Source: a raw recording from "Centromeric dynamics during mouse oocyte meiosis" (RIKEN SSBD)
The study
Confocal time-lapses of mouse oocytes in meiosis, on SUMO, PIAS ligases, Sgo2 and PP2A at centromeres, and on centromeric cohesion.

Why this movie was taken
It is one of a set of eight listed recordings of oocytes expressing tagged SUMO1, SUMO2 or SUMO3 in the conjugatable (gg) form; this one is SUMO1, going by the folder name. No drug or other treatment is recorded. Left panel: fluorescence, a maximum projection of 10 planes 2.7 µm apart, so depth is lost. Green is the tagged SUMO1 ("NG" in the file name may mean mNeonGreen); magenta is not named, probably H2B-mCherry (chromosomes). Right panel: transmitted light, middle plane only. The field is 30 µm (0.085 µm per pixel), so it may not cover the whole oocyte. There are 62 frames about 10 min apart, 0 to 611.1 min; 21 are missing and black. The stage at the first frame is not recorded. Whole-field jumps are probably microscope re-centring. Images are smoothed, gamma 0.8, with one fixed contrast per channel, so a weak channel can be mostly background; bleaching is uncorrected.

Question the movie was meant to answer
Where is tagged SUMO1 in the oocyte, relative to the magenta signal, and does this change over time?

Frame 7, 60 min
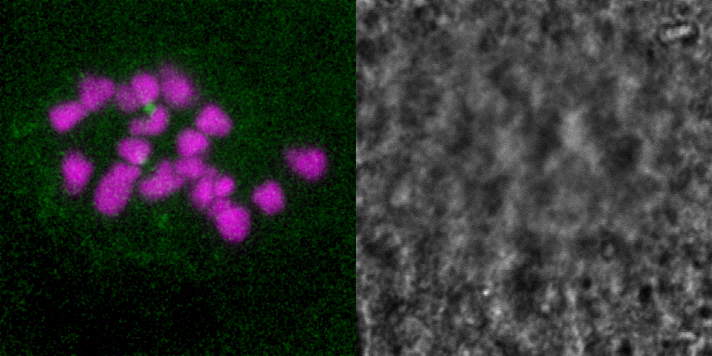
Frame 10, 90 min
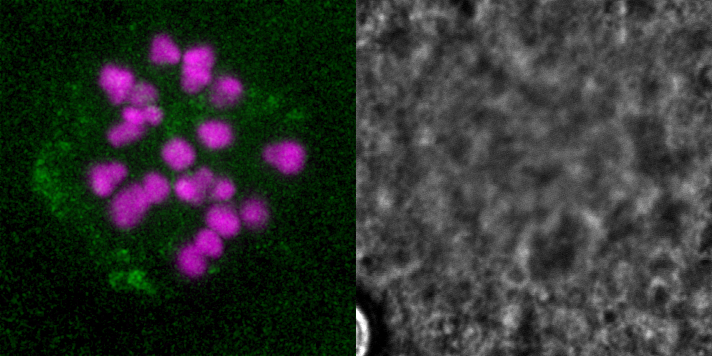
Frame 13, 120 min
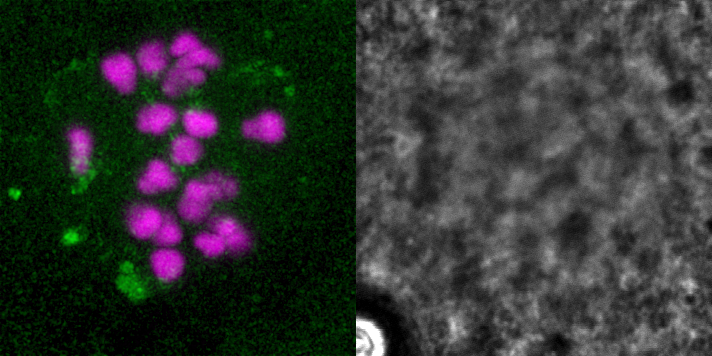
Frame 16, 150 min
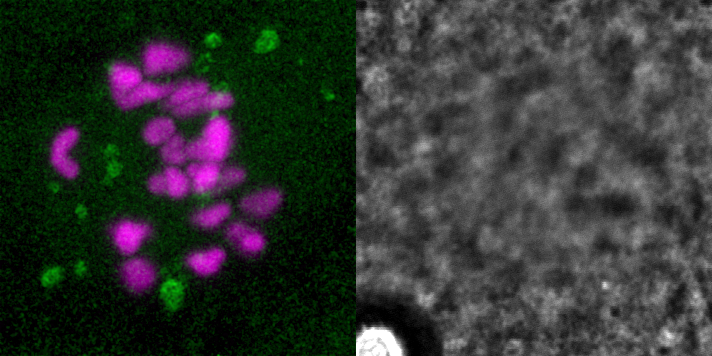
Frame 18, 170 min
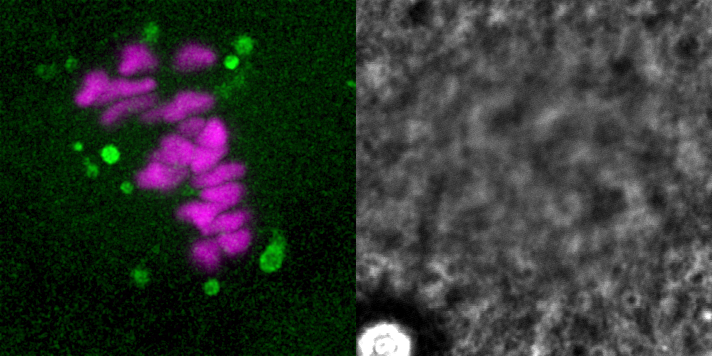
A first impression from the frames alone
SUMO1 arcs at the old nuclear boundary become clumps, then round and hollow bodies, then disappear before anaphase. Seen: faint SUMO1 patches lie on a curve about the size of the lost germinal vesicle at 60-90 min. They become irregular clumps at 120 min, discrete round bodies at 150-170 min, and a shell with a dim core at 220-230 min. None is left at 260 min. They carry no evident H2B and do not form two poles. Established: RanGAP1 is a major SUMO1 target that associates with nuclear pore proteins. Inference: envelope or pore-containing membrane may round up into chromatin-free vesicles or annulate-lamellae-like bodies, which would explain both the boundary position and the hollow form. Condensates, aggregates of overexpressed tag and microtubule-organising material remain possible. The background does not predict this ordered sequence.

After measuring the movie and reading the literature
SUMO1 patches at old nuclear boundary round up
In four of four mouse oocytes making tagged SUMO1, round SUMO1 bodies appeared outside the chromosomes after nuclear breakdown and were gone long before the chromosomes separated; three showed them arising from patches at the old nuclear edge, and one oocyte each with SUMO2 and SUMO3 showed nothing comparable.

What the bodies are made of cannot be tested here: there is no envelope marker, no conjugation-dead SUMO1 and no raw z-plane. What they do is clear enough. In this oocyte, faint SUMO1 patches lie on a curve outside the bivalents at 60-90 min, become clumps by 120 min and round bodies by 150-170 min, shrink, and are gone at 260 min apart from small spots. Area rises to 25.5 um2 and falls to zero. Noise and bleaching do not explain this.

Round bodies occur in 4 of 4 SUMO1 oocytes and the sequence from patches in 3 of 4; L1 lacks the needed frames. L6 shows it best: a rim becomes arcs, then clumps, then round bodies at about the same place. I followed this by eye, with four frames missing in the key interval. L2, slower to lose its nucleus, is later throughout. Anaphase I is seen in 3 of 4, always after the bodies have gone; L2 is still aligned long after. The one SUMO2 and one SUMO3 oocyte lack comparable bodies, though SUMO2 has tiny late patches. Four of four against none of two (p = 0.067) only suggests a SUMO1 preference.

Several measurements limit the first reader's wording. Bodies overlap chromatin more than chance in some frames of the other cells, probably through projection. Only 12 of 66 profiles have a dim centre, and the main shell is only 24-31% dimmer inside and has no dim core 10 min later. Patches in L2 lie 15-20% inside its starting nucleus. A drop from 270,000 to 96,000 units in 10 min suggests that bodies can leave the sparse stack. Projection may merge separate bodies into clumps or imitate a ring, but would not recreate the order in several cells.

I favour SUMO1 conjugates on nuclear-envelope remnants, at about 65%, as inference. The nearest paper opened reports lamin A/C fragments keeping the former nuclear outline in pro-MI mouse oocytes, overlapping ER and later lost (PMC4317492). SUMO1-RanGAP1 at annulate lamellae and RanBP2's preference for SUMO1 fit a pore version, but that complex goes to kinetochores and spindle in mitosis. Overexpression aggregates are the chief rival, at about 20%.

Persistence of envelope remnants is thus known. What remains new is the SUMO1 mark and its rounding and loss, not found in the passages read. The source paper and two older SUMO-1 oocyte papers were not read. Lamin, RanGAP1/RanBP2 and ER staining with conjugation-dead and endogenous SUMO1 would decide.

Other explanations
1. Aggregates of overexpressed tag, or degradative bodies (about 20%). For: exogenous protein, round bodies, clearance; no conjugation-dead control, so this test is missing. Against: rim origin in L6 and L2, bodies in 4 of 4 SUMO1 cells and 0 of 2 SUMO2/3 cells. Expression cannot be compared because contrast is set per movie. L2, whose first frame is also very bright, still shows bodies, so a bright first frame alone does not hide them.
2. Condensate forming at the boundary (about 8%). For: rounding, some dim cores. Against: textured irregular clumps before rounding. Not separable from membrane here.
3. Microtubule-organising material (about 5%). For: MTOCs lie around the nuclear region in prometaphase (established knowledge). Against: no gathering at two poles, loss while the metaphase plate persists. No MTOC marker.
4. Imaging artefact (about 2%). The sequence in four cells, unsaturated shells and the 0 count on inverted images oppose it. Projection effects: 10 planes at 2.7 um are sparse for bodies of about 1 um, so bodies can flicker or be missed (the frame 18 to 19 drop may be this), bodies at different depths can look like one clump that later 'resolves', and overlap with chromatin is inflated. A projected shell has its core filled in, but several dots could also mimic a ring. Projection could not make the rim, rounding and loss recur in order across cells. Excerpting: missing frames hide the L1 transition and key L6 steps, and SUMO2/3 frames are also missing, but SUMO2 has 7 usable frames from 70 to 210 min and SUMO3 has 9 from 70 to 220 min, all without such bodies.
The bright intranuclear spot at 20-60 min and the green cortical body after anaphase are separate; the latter also occurs with SUMO2 and looks like midzone/midbody.

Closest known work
NEAREST, opened (passages): PMC4317492. In mouse oocytes lamin A/C fragments preserve the former nuclear structure in pro-MI, overlap ER and disappear by MII. Same: place and rough timing. Left as new: a SUMO1 label on structures there and the live order patches, clumps, round bodies, loss.
PMC6164426, opened (passages): lamina structures persist for hours after NEBD in mouse oocytes; no SUMO.
PMC7188254, opened (passages): lamin C2 lost after NEBD; no SUMO.
PMC4671610, opened (passages): YFP-SUMO1 with RanGAP1 at pores and annulate lamellae; somatic cells, and pores disassemble in mitosis.
PMC12246119, opened (passages): RanBP2 prefers SUMO1-RanGAP1; kinetochore and spindle location in mitosis.
PMC13180977, opened (passages): RanBP2-dependent annulate lamellae in somatic cells.
PMC11503394, opened (passages): lamins and Nup160 in mouse oocytes; no SUMO; lamin A/C said to surround the metaphase spindle, Nup160 at poles, which differs from these bodies.
PMC4616058 and PMC11496499, opened (passages): SUMO-1 said to be on the spindle, SUMO-2/3 on chromatin; no such bodies in the passages read.
PMC4319955, opened (passages): live lamin B1 disassembly and MTOCs; no SUMO.
NOT OPENED: Wang 2010 (Cell Cycle) and Yuan 2014 (Mol Reprod Dev), SUMO-1 in mouse oocytes, cited; either could already describe this.

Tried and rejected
Rejected: noise (inverted image gives 0 objects from frame 4), bleaching (background persists), saturation as the cause of the main rings (0 and 3 px), two-pole fate.
Narrowed on re-check: 'no H2B' (overlap exceeds the field share in several L6, L1 and L2 frames), 'hollow' (12 of 66 profiles), 'at the GV boundary' (15-20% inside the L2 GV), 'SUMO1-specific' (p = 0.067), 'recruitment' (threshold and compaction not excluded). Corrected: the ring radius unit is 0.51-0.64 um.
Unusable: first-frame GV masks for main, L6 and L1. Not run: formal tracking, ring noise null, single planes, SUMO2 L16 and SUMO3 L20, expression comparison. The last literature search failed on quota.

